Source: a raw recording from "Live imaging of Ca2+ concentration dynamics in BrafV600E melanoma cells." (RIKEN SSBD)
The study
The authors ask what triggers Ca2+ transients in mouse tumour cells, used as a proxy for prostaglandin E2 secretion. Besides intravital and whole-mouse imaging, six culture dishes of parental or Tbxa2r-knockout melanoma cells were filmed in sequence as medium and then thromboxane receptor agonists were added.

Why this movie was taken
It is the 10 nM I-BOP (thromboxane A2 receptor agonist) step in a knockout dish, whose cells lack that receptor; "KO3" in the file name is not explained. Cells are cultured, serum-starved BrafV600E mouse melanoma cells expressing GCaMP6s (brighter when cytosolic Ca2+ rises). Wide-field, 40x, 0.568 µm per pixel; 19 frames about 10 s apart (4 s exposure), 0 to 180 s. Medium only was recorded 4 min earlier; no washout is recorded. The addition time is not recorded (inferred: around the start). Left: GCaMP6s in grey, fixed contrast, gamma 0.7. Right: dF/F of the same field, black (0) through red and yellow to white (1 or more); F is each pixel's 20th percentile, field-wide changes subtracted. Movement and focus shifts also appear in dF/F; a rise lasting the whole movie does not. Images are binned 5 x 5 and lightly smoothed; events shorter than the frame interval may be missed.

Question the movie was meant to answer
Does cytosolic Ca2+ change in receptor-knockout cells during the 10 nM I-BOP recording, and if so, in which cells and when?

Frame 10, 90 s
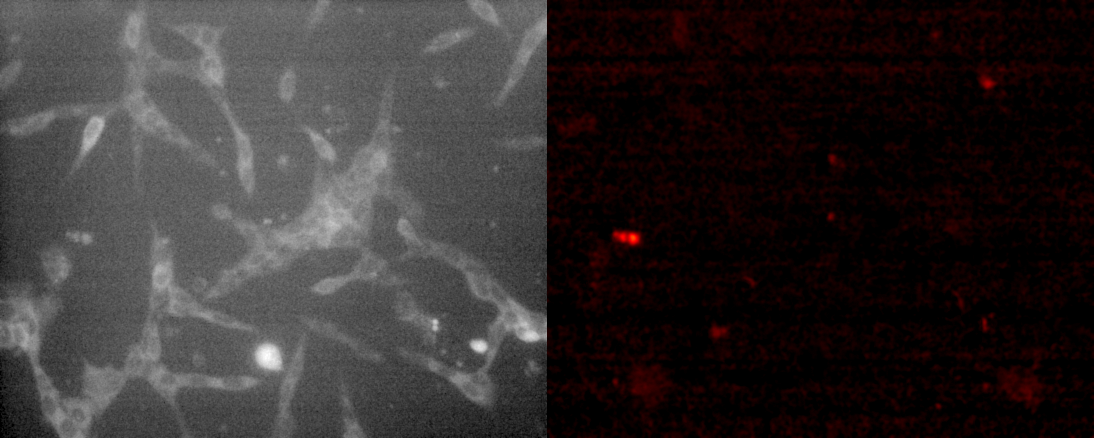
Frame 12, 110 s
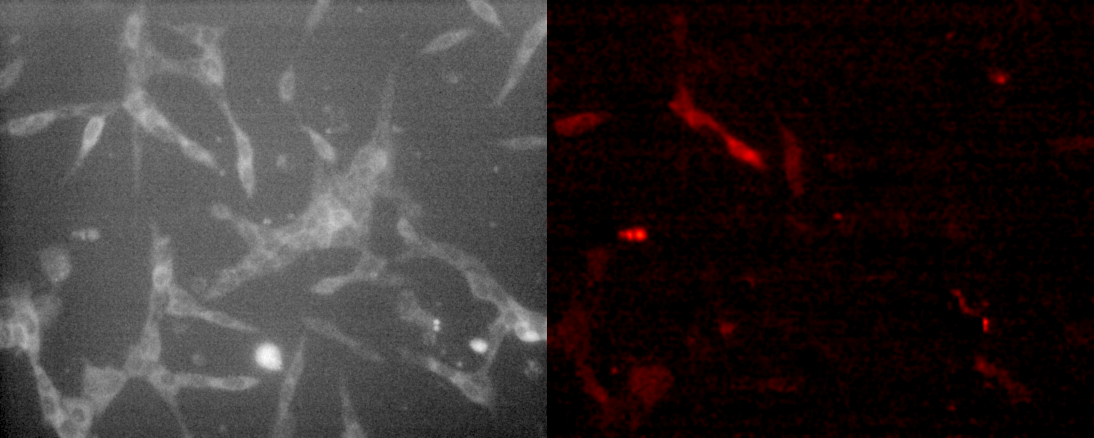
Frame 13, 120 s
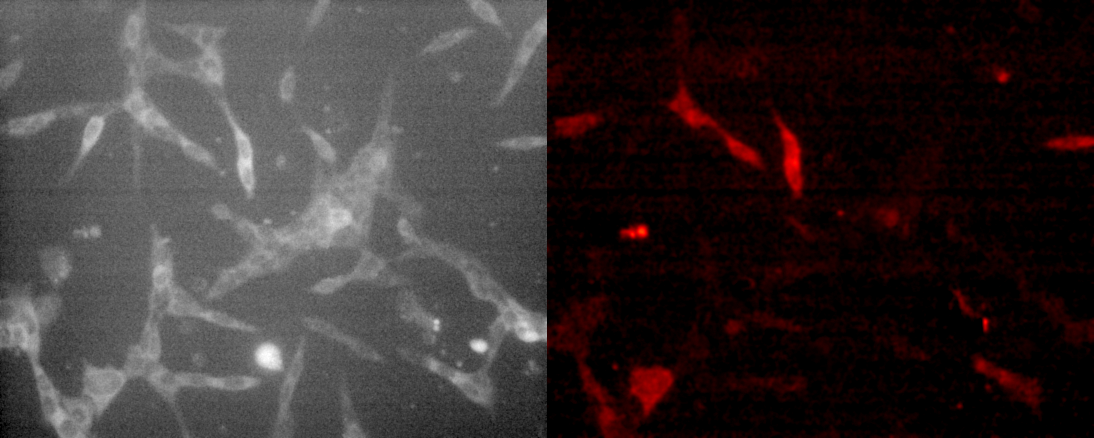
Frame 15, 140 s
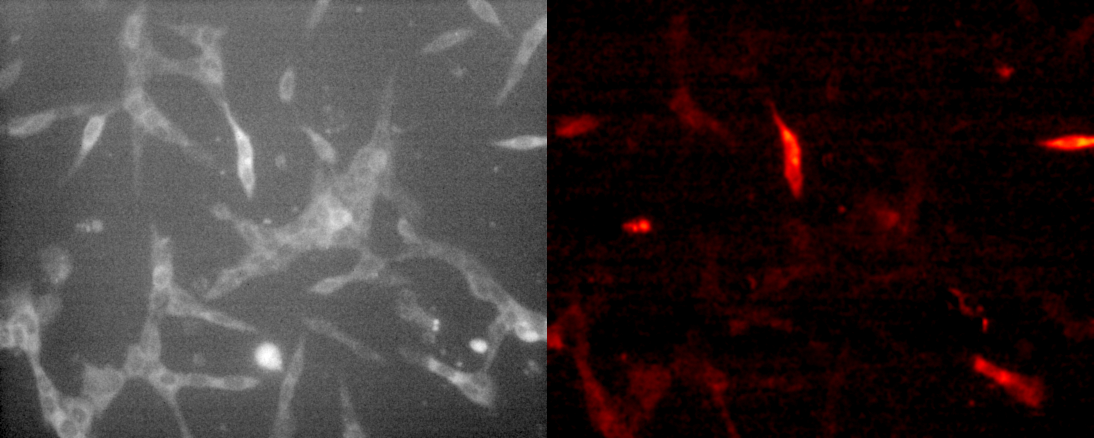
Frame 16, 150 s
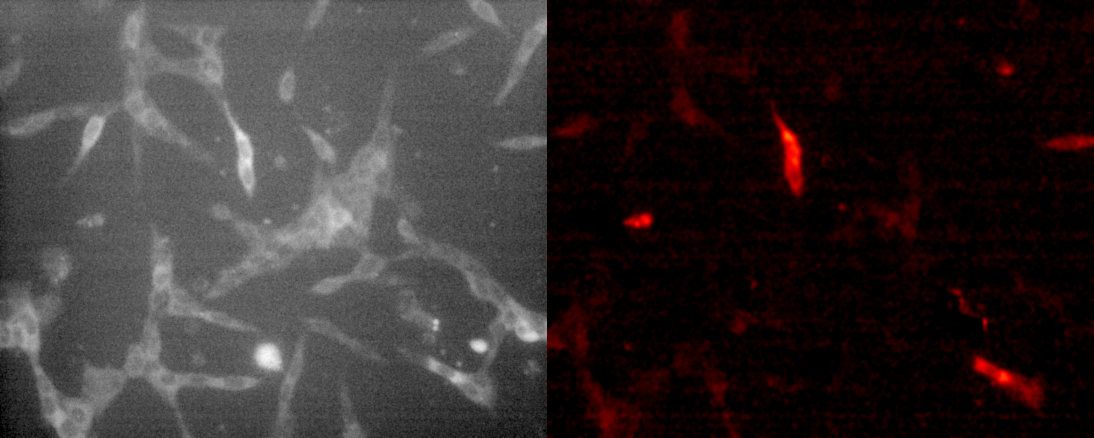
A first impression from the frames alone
Receptor-knockout cells fire Ca2+ transients in a late cluster after about 90 s of near silence. Seen: attached cells stay near baseline to about 60 s, with only weak candidates at 70-90 s. Separated cells then rise between 100 and 130 s, each with its own time course, and brighten without moving. Known: the Gq-coupled thromboxane receptor is the expected I-BOP target and should be absent. Inference: independent spontaneous firing would be expected to spread more evenly over 180 s, so the bunching suggests a shared trigger. That trigger could be late agonist on another target, released ATP, a flow stimulus or residual receptor. Chance in one short recording is also possible.

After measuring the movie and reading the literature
Late Ca2+ burst in cells lacking thromboxane receptor
In one of three recordings of melanoma cells that should lack the thromboxane receptor, calcium rose together at 11 separate places after about 100 seconds, but the same cells did not repeat it at 50 times the dose and one plain-medium control showed a slower, weaker late rise, so the cause is unknown and a drug response is not shown.

What cannot be tested comes first. This dish's medium-only step, the addition time, vehicle, apyrase, antagonist and knockout checks are unavailable. The burst is seen; its cause is not.

I-BOP is expected to act through the Gq-coupled thromboxane receptor (PMC13039517 abstract), so knockout cells should ignore it. In this knockout recording they are nearly silent to about 90 s and then brighten: 17 of 17 stationary event regions reach half-rise at or after 100 s, and 11 of 11 well-spaced regions peak at 120-180 s. Active cell area goes from 0.03% to 18.1%. Background-subtracted grey values at sites chosen as responders rise up to 3.3-fold, while non-responding sites stay at 0.84-1.17. The field neither moves nor defocuses, although background does rise. Display processing did not make the burst: it is in the grey panel, and shifting the stack 80 s earlier leaves it visible. The bunching beats shuffled timing (p<0.001), but only p=0.047 when eight widely spaced, detrended regions are used, in a movie picked for its burst.

A shared trigger is therefore plausible for this one recording; a drug effect is not shown. The second knockout dish at the same dose has scattered, unsynchronised events. In the same cells at 500 nM, 1 of 12 sites passes 1.5-fold against 11 of 12 before, though desensitisation could contribute because baselines are 1.08-1.40x higher. One parental dish given medium alone also rises late (8.9% of cell area; 1.32x against 1.09x elsewhere). That rise is slower, less transient and in denser cells: an analogy, not a replicate.

My leading explanation, about 40%, is agonist-independent activity after addition or handling, perhaps through ATP, a known hazard of cultured cells (PMC5610203; PMC2857883, a check, much faster). Two other knockout recordings, presumably with additions, did not bunch, which counts against it. Chance or local spread is about 28%: the touching diagonal cells peak in turn. Off-target agonist or residual receptor is about 15%, light about 12%, artefact about 5%.

The source paper was not found, so Supplementary Figure 5B is unseen. What is left as new is small: one late burst in one recording of receptor-knockout melanoma cells. Its practical use is a caution that a late synchronous Ca2+ rise here, without the dish's own medium control, should not be scored as a receptor response.

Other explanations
1. Spontaneous activity synchronised by chance or by local cell-to-cell spread, about 28%. For: unsynchronised transients in KO 10 nM and WT U46619; events in WT2 before any addition; touching diagonal cells peak at 110 then 120 s; only one of three knockout movies bunches; evidence drops to p 0.047 for eight widely spaced, detrended regions. Against: p at most 0.0015 in undetrended tests; distant cells take part.
2. I-BOP on another target, or residual receptor, about 15%. For: agonist nominally present; late arrival possible; cells sit 1.08-1.40x above their earlier level in the 500 nM movie, so desensitisation could explain its silence. Against: no repeat in the second knockout dish, no increase with dose, late rise without agonist in WT3.
3. Light-induced Ca2+ from repeated 4 s exposures, about 12%. For: late elapsed time in this movie and WT3. Against: KO 10 nM, KO3 500 nM and WT U46619 had the same schedule without late bunching.
4. Artefact, about 5%. For: background rise. Against: stable non-responders, no drift or focus loss.

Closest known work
Nearest opened: PMC5610203 (passages), review: ATP is released from practically every cultured cell type during rinsing or medium change, and can drive Ca2+ waves through purinoceptors. Same: a possible Ca2+ response to handling without the intended ligand. Differs: no thromboxane receptor knockout or ~100 s delay in the passages read. Left as new: only a late burst in one recording of Tbxa2r-knockout melanoma cells, cause untested.
PMC2857883 (opened, passages): injury-conditioned medium raises Ca2+ in A549 cells, imaged 10 s after addition, abolished by apyrase; scrape-induced waves over 30-40 s. Same: ATP-mediated Ca2+ in cancer cells. Differs: faster and wound-induced.
PMC10945702 (opened, passages): Ca2+ transients trigger PGE2 discharge in MDCK cells; notes frequent transients in melanoma tissue (cites Konishi 2021, not opened). Same: melanoma Ca2+ transients. Differs: my word search for 'thromboxane' and 'I-BOP' returned no such passage.
PMC13039517 (abstract only): TP structures with I-BOP and U46619 and Gq; no knockout cells.
PMC8718804 (abstract only): blue-light phototoxicity in PC3 cells; motility, not Ca2+.

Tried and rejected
Drift, focus and lamp change as cause: rejected. Moving debris as cells: excluded by motion and coverage. Percentile baseline hiding early events: rejected by the 80 s shift. Front across the field: none found at 12 sites. Repeat in second knockout dish: scattered events only. Repeat at 500 nM in the same sites: 1 of 12; the raw measurement does find that 1.91x case, so the silence of the others is not blindness, though automated dF/F detection gave only 3-4 regions. WT2 pre as clean control: rejected, 2.65 px drift and about 10% sharpness loss; its synchrony p ranged from 0.0002 to 0.92 with threshold, spacing and detrending. Binomial onset tests: secondary only, since regions are not independent.

Could averaging, projection or excerpting produce it? Clipped dF/F, field subtraction and 5 x 5 binning could hide small, brief or falling signals, but the rises are present in the separately rendered grey panel. The 3-minute excerpt does limit it: activity between recordings is unseen, so 'late' is relative to an arbitrary start. Event maps use a maximum projection, which selects responders.

